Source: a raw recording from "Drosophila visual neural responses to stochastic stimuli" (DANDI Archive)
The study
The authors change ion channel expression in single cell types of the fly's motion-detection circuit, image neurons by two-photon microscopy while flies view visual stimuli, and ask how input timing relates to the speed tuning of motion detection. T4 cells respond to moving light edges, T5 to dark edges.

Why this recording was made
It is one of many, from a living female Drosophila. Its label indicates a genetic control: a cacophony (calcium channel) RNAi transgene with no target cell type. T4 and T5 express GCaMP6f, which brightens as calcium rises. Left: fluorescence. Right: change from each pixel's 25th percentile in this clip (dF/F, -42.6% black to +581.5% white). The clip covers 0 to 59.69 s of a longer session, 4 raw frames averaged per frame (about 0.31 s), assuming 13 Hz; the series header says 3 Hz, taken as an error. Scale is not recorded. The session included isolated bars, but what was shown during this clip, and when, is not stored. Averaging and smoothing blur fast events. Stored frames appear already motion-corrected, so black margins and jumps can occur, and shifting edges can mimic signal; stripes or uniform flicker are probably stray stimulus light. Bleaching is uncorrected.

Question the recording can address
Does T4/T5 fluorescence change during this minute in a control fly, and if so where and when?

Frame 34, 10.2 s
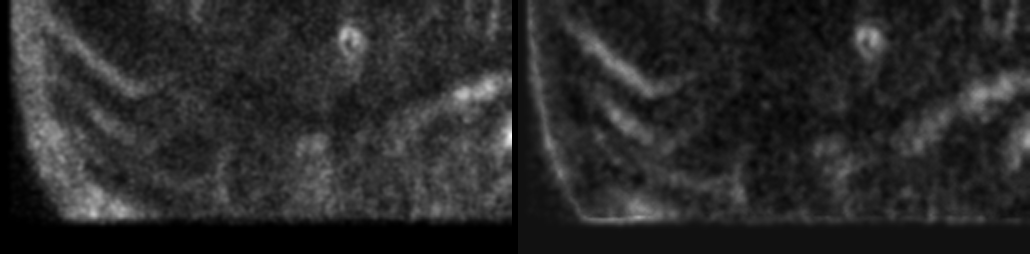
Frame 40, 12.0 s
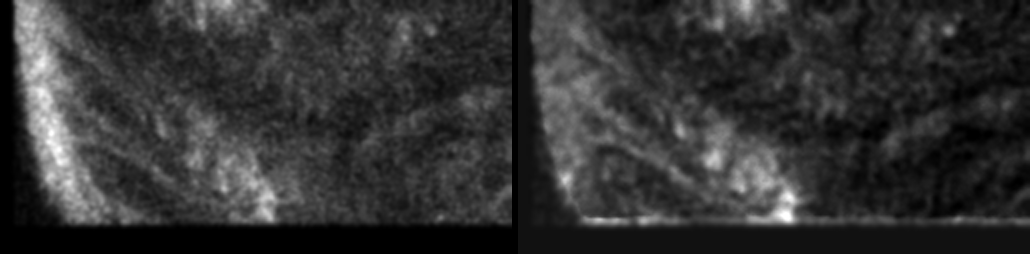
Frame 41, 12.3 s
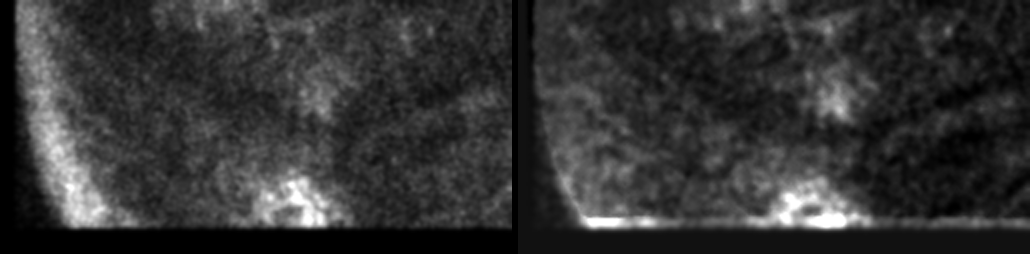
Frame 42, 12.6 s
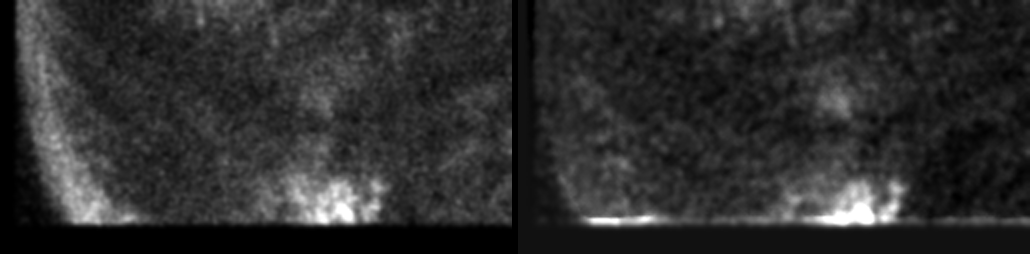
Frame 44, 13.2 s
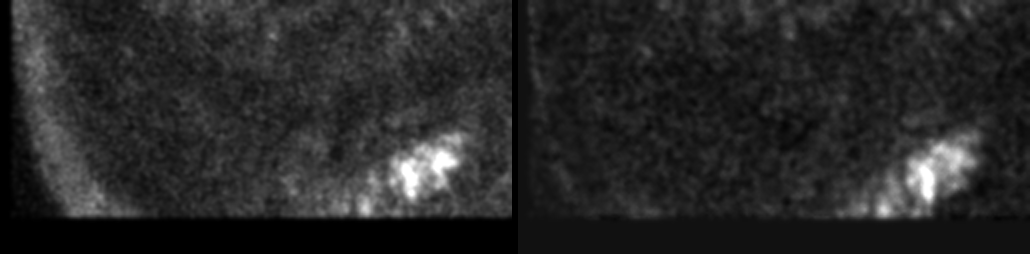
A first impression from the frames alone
The marginal band carries a front in bouts 1 and 3, in opposite orders, but stays silent in 2 and 4. Seen: the band more than doubles in bouts 1 and 3. The rise runs from the far end to the base in bout 1 and from the base to the far end in bout 3. The band stays near rest in bouts 2 and 4, and at 59.4-59.7 s (bout 5) it rises again. Thus the same band follows both directions while the inner tracks split by direction. Inference: the band is a retinotopic dendrite layer of one class, T4 or T5, holding all direction subtypes, and alternate stimuli have opposite edge polarity.

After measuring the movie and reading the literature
Motion-detector input layer answers alternate sweeps, both directions
In a living fly, a curved layer of motion-detector cells lit up as a travelling front in two of four complete visual events, in opposite directions, and showed no front in the other two, most simply because it holds input branches of cells that see only one edge polarity, probably bright edges; this reading is inferred, as no stimulus log exists.

Two things cannot be tested here: which edge polarity was shown, because no stimulus log exists, and which cell class fills the band, because both T4 and T5 carry the sensor. T4 cells answer bright edges and T5 dark ones, with dendrites in the innermost medulla and lobula respectively; T4 fibres cross the chiasm to the lobula plate.

What is seen: in 2 of 4 complete bouts the curved band rises to 2.7 and 3.0 times rest, from the far end to the base in bout 1 and the reverse in bout 3, with the same order at four depths. In the other two the band changes by 0.08 or less during bright inner sweeps. Quiet stretches can give high rank correlations by chance, and each front lasts two averaged frames. Averaging blurs timing but cannot produce opposite orders; the excerpt cuts bout 5.

The first reading needs narrowing. Bout 1 starts with a synchronous step before its front. A basal patch brightens after the bout 2 sweep, and bout 5 shows no order.

The useful test is inside the movie. Inner tissue is swept left to right in bouts 1 and 2, and right to left in 3 and 4, so direction cannot explain why the band answers only one of each pair. This pairing is complete in 3 of 6 flies, partial in two and not shown in one, where bout 1 ran the opposite way. In the main fly 86% of the odd-only pixels lie in the band and process region, and inner tissue mostly responds to both kinds. After subtracting neighbouring tissue, the processes also favour odd bouts, though one keeps a small even-bout response.

Among five other movies, two show a comparable band, and both rise strongly in bouts 1 and 3. Opposite orders could be measured in one, cleanly only in bout 3. That fly also has a slow band rise after bout 2, so even-bout silence does not fully repeat.

I infer a pooled dendrite layer of one edge polarity (0.85), most likely T4 and bright edges (0.72). No even-only layer is in view, so the mirror case, T5 and dark edges, stays open.

The source paper could not be opened. The nearest opened paper images T4 and T5 dendrites separately in medulla and lobula; another describes opening recordings with bright and dark edges in four directions. A layer mixing all subtypes should follow both directions. This is a clear picture of known organisation, not a new finding.

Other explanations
1. Band is T5 dendrites (lobula layer 1) and odd bouts are dark edges. For: same logic with polarity swapped; no even-only layer in view to settle it. Against: thin outer band giving off a fan of fibres looks like M10 plus chiasm; shape only. 0.13.
2. Alternate bouts differ in contrast, speed or size, not polarity. For: no log. Against: inner sweeps are at similar pace and only moderately weaker in even bouts, 2.67 and 2.90 against 3.61 and 3.74. 0.08, overlapping the main explanation.
3. Direction selectivity of the band. Against: it answers both directions and skips bouts 2 and 4, which share inner directions with 1 and 3. 0.02.
4. Tilt, focus or edge motion. Against: same order at four depths; vertical jumps elsewhere cause no rise; odd-bout rises recur in 2 of 2 other flies with a band. Depth shifts were not measured directly. 0.02.
5. Scattered light from inner tissue. Against: inner tissue is bright in even bouts while the band stays at 0.08 and 0.02. 0.01.
6. Stray stimulus light. Cannot be excluded for the early synchronous step; for moving fronts 0.02, because in frames 34-37 processes are sharply outlined and the field is not uniformly lit.
7. Shared polarity but different reason for late slow rises (offset, return to grey, spontaneous activity): untested.

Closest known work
Nearest opened: PMC5737883 (passages), calcium imaging of T4 and T5 dendrites with ROIs on medulla or lobula dendrites. Same: separates classes by dendritic layer. Differs: one subtype (c), direction-tuned, gratings/reverse-phi. Left as new: only a view of a pooled dendrite layer following two opposite sweeps, which is expected.
PMC13211874 (opened, passages): T4/T5 recordings always start with ON and OFF edges in four directions, used to sort terminals. Same: likely kind of opening stimulus. Differs: different study and terminals, not a dendrite band.
PMC13096777 (opened, passages): T4 dendrites in innermost medulla respond to bright edges, T5 in lobula to dark; overlapping dendrites of different subtypes mix signals. Differs: solitary T4c dendrites.
PMC6797552 (opened, passages): anatomy of M10, chiasm, lobula plate; no activity.
PMC5582866 (opened, passages): ON/OFF edge direction selectivity about 0.8 in lobula plate layers; not pooled dendrites.
Maisak et al. 2013, cited in these papers, is a lead and was not opened.

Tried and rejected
Direction as explanation of the band's silence (rejected by matched inner directions). Registration jumps or tilt. Scattered light. Rank order alone as proof: quiet windows reach |rho| 0.95. Whole-field order without removing slow patches was mixed, including rho -0.53 in the slo control's bout 2; repeated with slow patches removed and x<150 left out, giving 3 of 6 complete, 2 partial, 1 not shown. Search for an even-only partner layer: essentially none in view. First script failed on a missing module. Searches for dendritic calcium and pooled-layer waves found no direct match.

